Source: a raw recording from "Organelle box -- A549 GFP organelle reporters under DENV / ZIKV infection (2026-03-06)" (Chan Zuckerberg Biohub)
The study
Live human A549 lung adenocarcinoma cells, each well carrying one GFP-tagged organelle marker, were imaged in 3D every 6 h on a spinning-disk confocal in two uninfected wells, one Dengue-infected well and one Zika-infected well.

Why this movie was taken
It is one field of uninfected control well A2, part of a collection for comparing organelles with and without infection; it was not chosen for what it shows. Left: GFP-tagged TOMM70, a mitochondrial outer membrane marker, as a maximum projection that may not span the cells' whole depth (gamma 0.7, fixed contrast; brightest parts can saturate). Right: label-free phase, one plane, reconstructed from brightfield. Scale 0.353 µm per pixel. There are only 4 frames, at 0, 6, 12 and 18 h after the first; the archive says filming began a few hours after virus was added to the infected wells. The caption lists frame 3 as having no cells in focus and shown black. Cells can move, divide or detach unseen between frames. Bleaching, drift and focus are not corrected. No channel marks nuclei or infection.

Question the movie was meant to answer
Without virus, do the mitochondrial signal, its arrangement in cells, and cell number and shape change over 18 h, and how?

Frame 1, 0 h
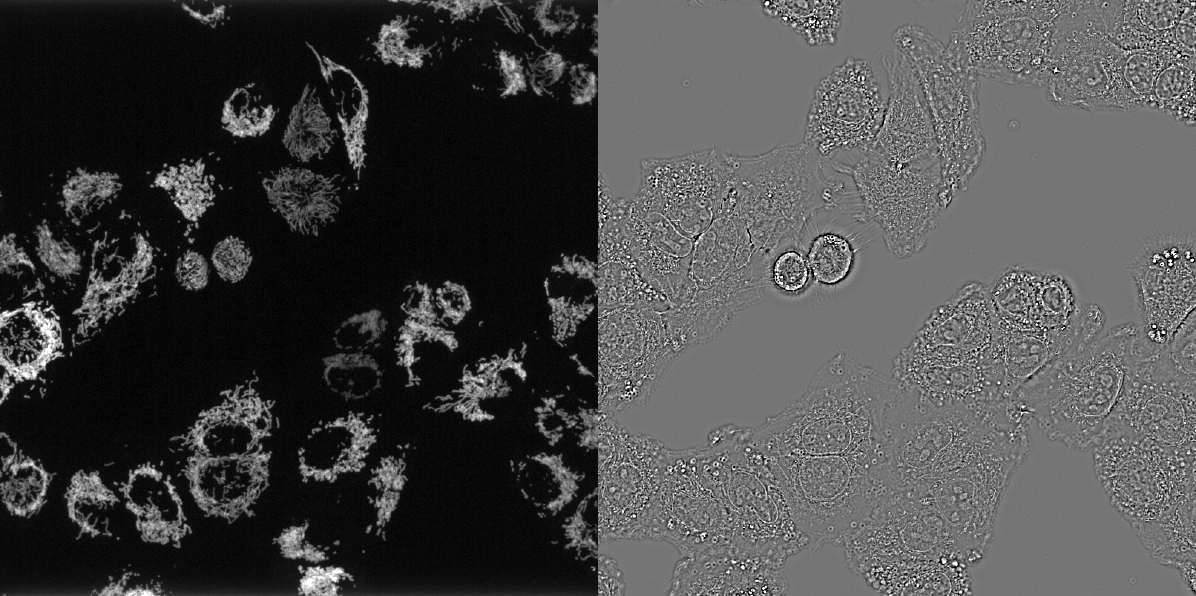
A549 cells, an epithelial line from a human lung tumour, are growing here as spread, flat islands with bare substrate between them, so they have room to migrate and divide. TOMM70 sits in the mitochondrial outer membrane, where it receives chaperone-bound precursor proteins for import; in other work it also links to antiviral MAVS signalling. Its GFP tag shows where the mitochondria lie and how they are shaped, but not their membrane potential or ATP output. Mitochondria normally fuse, divide and travel along microtubules, and this uninfected well tests how much that network and the population shift over 18 h without virus.

At the start the population looks healthy but varied. In many cells, mitochondria crowd around a dark nuclear space, with tubules reaching outward. Two dimmer neighbours hold long filaments radiating from a centre, probably along microtubules, while other cells carry shorter rods and dots. Signal differs severalfold between cells, probably because of unequal tag expression, though cell thickness also contributes. Two touching round, refractile cells trailing fine fibres, with mitochondria packed throughout, are probably daughters finishing division; rounding before detachment is the alternative, and the next frame may help decide.

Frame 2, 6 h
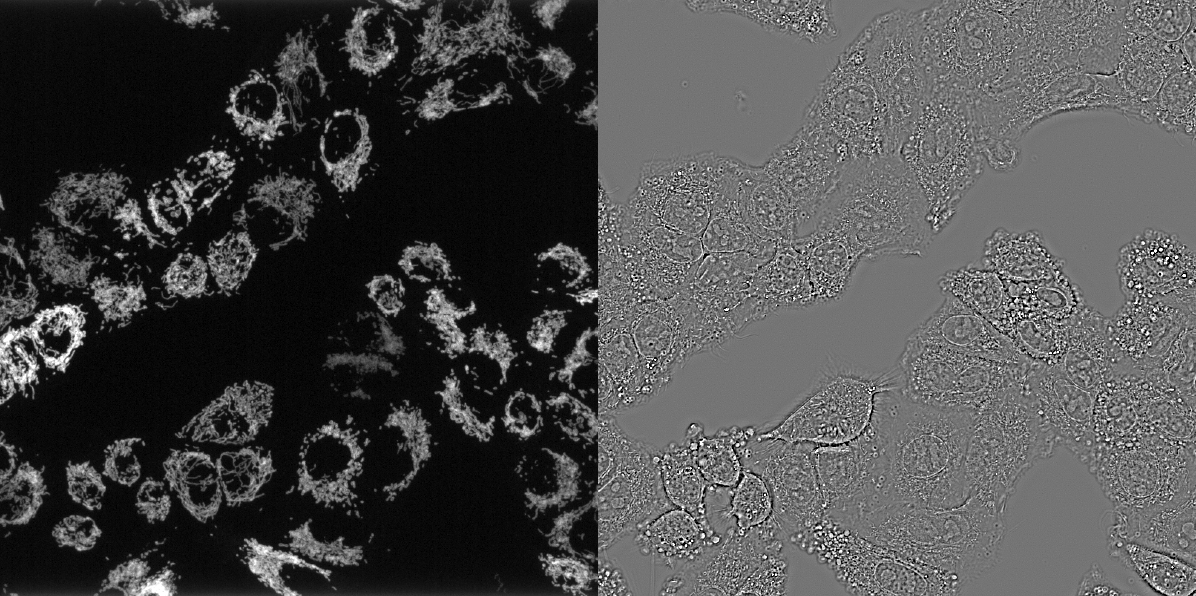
The uninfected cells are still dividing, spreading and joining up: nuclei in the field rise from roughly 45 to 60 by eye, and cells now cover about 74% of it rather than 66%. The two round cells have flattened into neighbouring cells at the island's edge, each with mitochondria around a nuclear space, which supports the division reading over detachment. In the lower-left island, four small, thick-edged cells now sit where about two larger ones were, and the lower member of the large ringed pair seems to be two cells. These are probably new daughters, though migration within the unseen 6 h could contribute. The upper member of that pair has drawn in to a thick-edged spindle held by fine fibres, perhaps preparing to divide. The upper cells form a more continuous band, as expected when spreading cells make new contacts.

Mitochondria remain a mix of tubules, rods and dots, with no population-wide fragmentation or collapse. Their arrangement follows each cell's state: small cells have compact rings, while flatter ones keep spread networks or a crescent beside the nucleus. The two faintest neighbours, in the lower island, are no fainter than at 0 h, so their dimness looks like a stable low tag level. Their mitochondria have gathered to one side, and the lower cell shows two nuclei side by side, or one deeply lobed nucleus.

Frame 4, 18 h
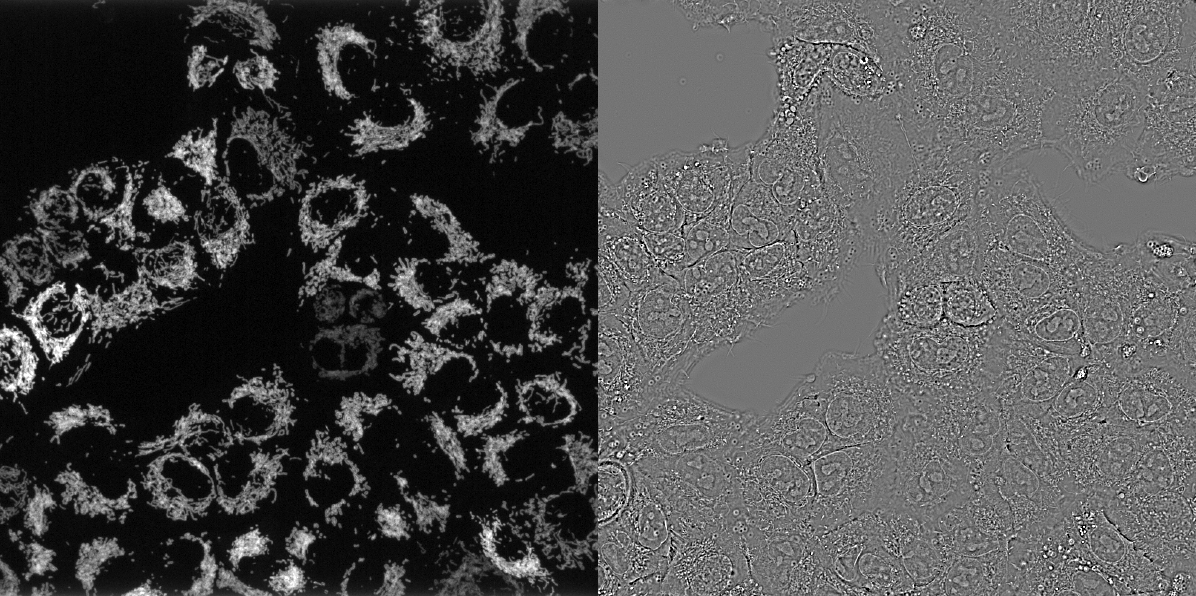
The uninfected cells have kept proliferating and spreading, turning separate islands into a nearly continuous sheet that covers close to 90% of the field. The upper and lower islands now meet, leaving only pockets of bare substrate, and nuclei number roughly 70. Division probably drives most of this, with migration contributing over the unseen 12 h. Two compact, thick-edged cells side by side near the top are probably recent daughters. The small thick-edged cells of the lower-left island have given way to flat ones, the contracted spindle beside them is gone, and four flat cells fill the place of that spindle and its two neighbours, as if it divided. A rounded cell at the field's left edge may be in division now.

Where the two faint cells lay, an equally faint cluster holds two compact cells above a cell whose two nuclear spaces are split by a mitochondrial strand. The lower cell already had this double nucleus at 6 h, so it is probably one binucleate or lobed cell that persisted. The compact pair replaces its single-nucleus neighbour and is probably that cell's daughters, both with the same low tag level.

Mitochondria remain tubules and short rods, often in crescents beside the nucleus, with no general fragmentation; their average signal is within a few percent of 0 h. The population grew denser while its mitochondria stayed broadly normal in form.

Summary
Uninfected A549 cells behave as a proliferating, motile epithelial population, and each cell rearranges its mitochondria as it rounds, divides and spreads. TOMM70-GFP marks the outer membrane, so it reports mitochondrial position and shape rather than activity. At 0 h, cells formed flat islands separated by bare substrate. Their mitochondria ranged from long radiating filaments to rods and dots, and a touching round pair had mitochondria packed throughout. By 6 h that pair had flattened into the island edge with mitochondria around nuclear spaces, which supports recent division. Four small cells occupied the place of about two larger ones in the lower-left island, probably new daughters, and a neighbour had contracted, perhaps to divide. The 12 h frame is unusable, so events between 6 and 18 h are inferred. By 18 h the upper and lower islands had met, leaving pockets of bare substrate. Division probably drove much of this, helped by migration and spreading. Mitochondria remained tubules and rods, often gathered beside the nucleus.

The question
This movie answers it partly. Nuclei in the field rise from roughly 45 to 60 to 70 by eye at 0, 6 and 18 h, and cell cover from about 66% to 74% to nearly 90%, though migration into the field cannot be separated from division. Shape changes cell by cell: round cells flatten, while new compact cells appear. The mitochondrial network shows no general fragmentation or collapse. Perinuclear crescents are no commoner at 18 h than at 0 h: about half the cells with a clear nucleus have a one-sided arrangement throughout. Mean signal within mitochondria stays within about 3%, so neither bleaching nor tag loss is evident, whereas cells differ severalfold; cell thickness and projection still limit claims about TOMM70 amount. Two other uninfected fields, one from the second well, also fill in over 18 h, but a few fields cannot represent uninfected cells generally.

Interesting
1. The two faintest cells at 0 h keep their low signal for 18 h, and one is replaced by an equally faint compact pair while the other remains with its double or lobed nucleus. Low tag expression may be inherited, through silencing or low transgene dose. Moderately confident; lineage tracking at 10-minute intervals and sorting dim clones would test it.
2. At 0 h, two dim cells hold long, radiating filaments while many brighter cells carry rods and dots. High TOMM70-GFP might alter mitochondrial shape, but brighter cells, including the probable new daughters of the ringed cell at 6 h, also hold long thin tubules. The two dim cells face each other at similar signal and may be sisters, so cell-cycle stage or flatness could explain their filaments. Low confidence; compare tubule length with expression in cells of matched thickness and stage, using an independent mitochondrial dye.
3. Crescents beside the nucleus are as common in the sparse islands at 0 h as in the near-continuous sheet at 18 h, which gives no support to new contacts causing them. Mitochondria may gather at the centrosome regardless of density, or those above and below the nucleus may be missed by the projection. Low to moderate confidence; image full depth with centrosome and nuclear markers, then depolymerise microtubules.

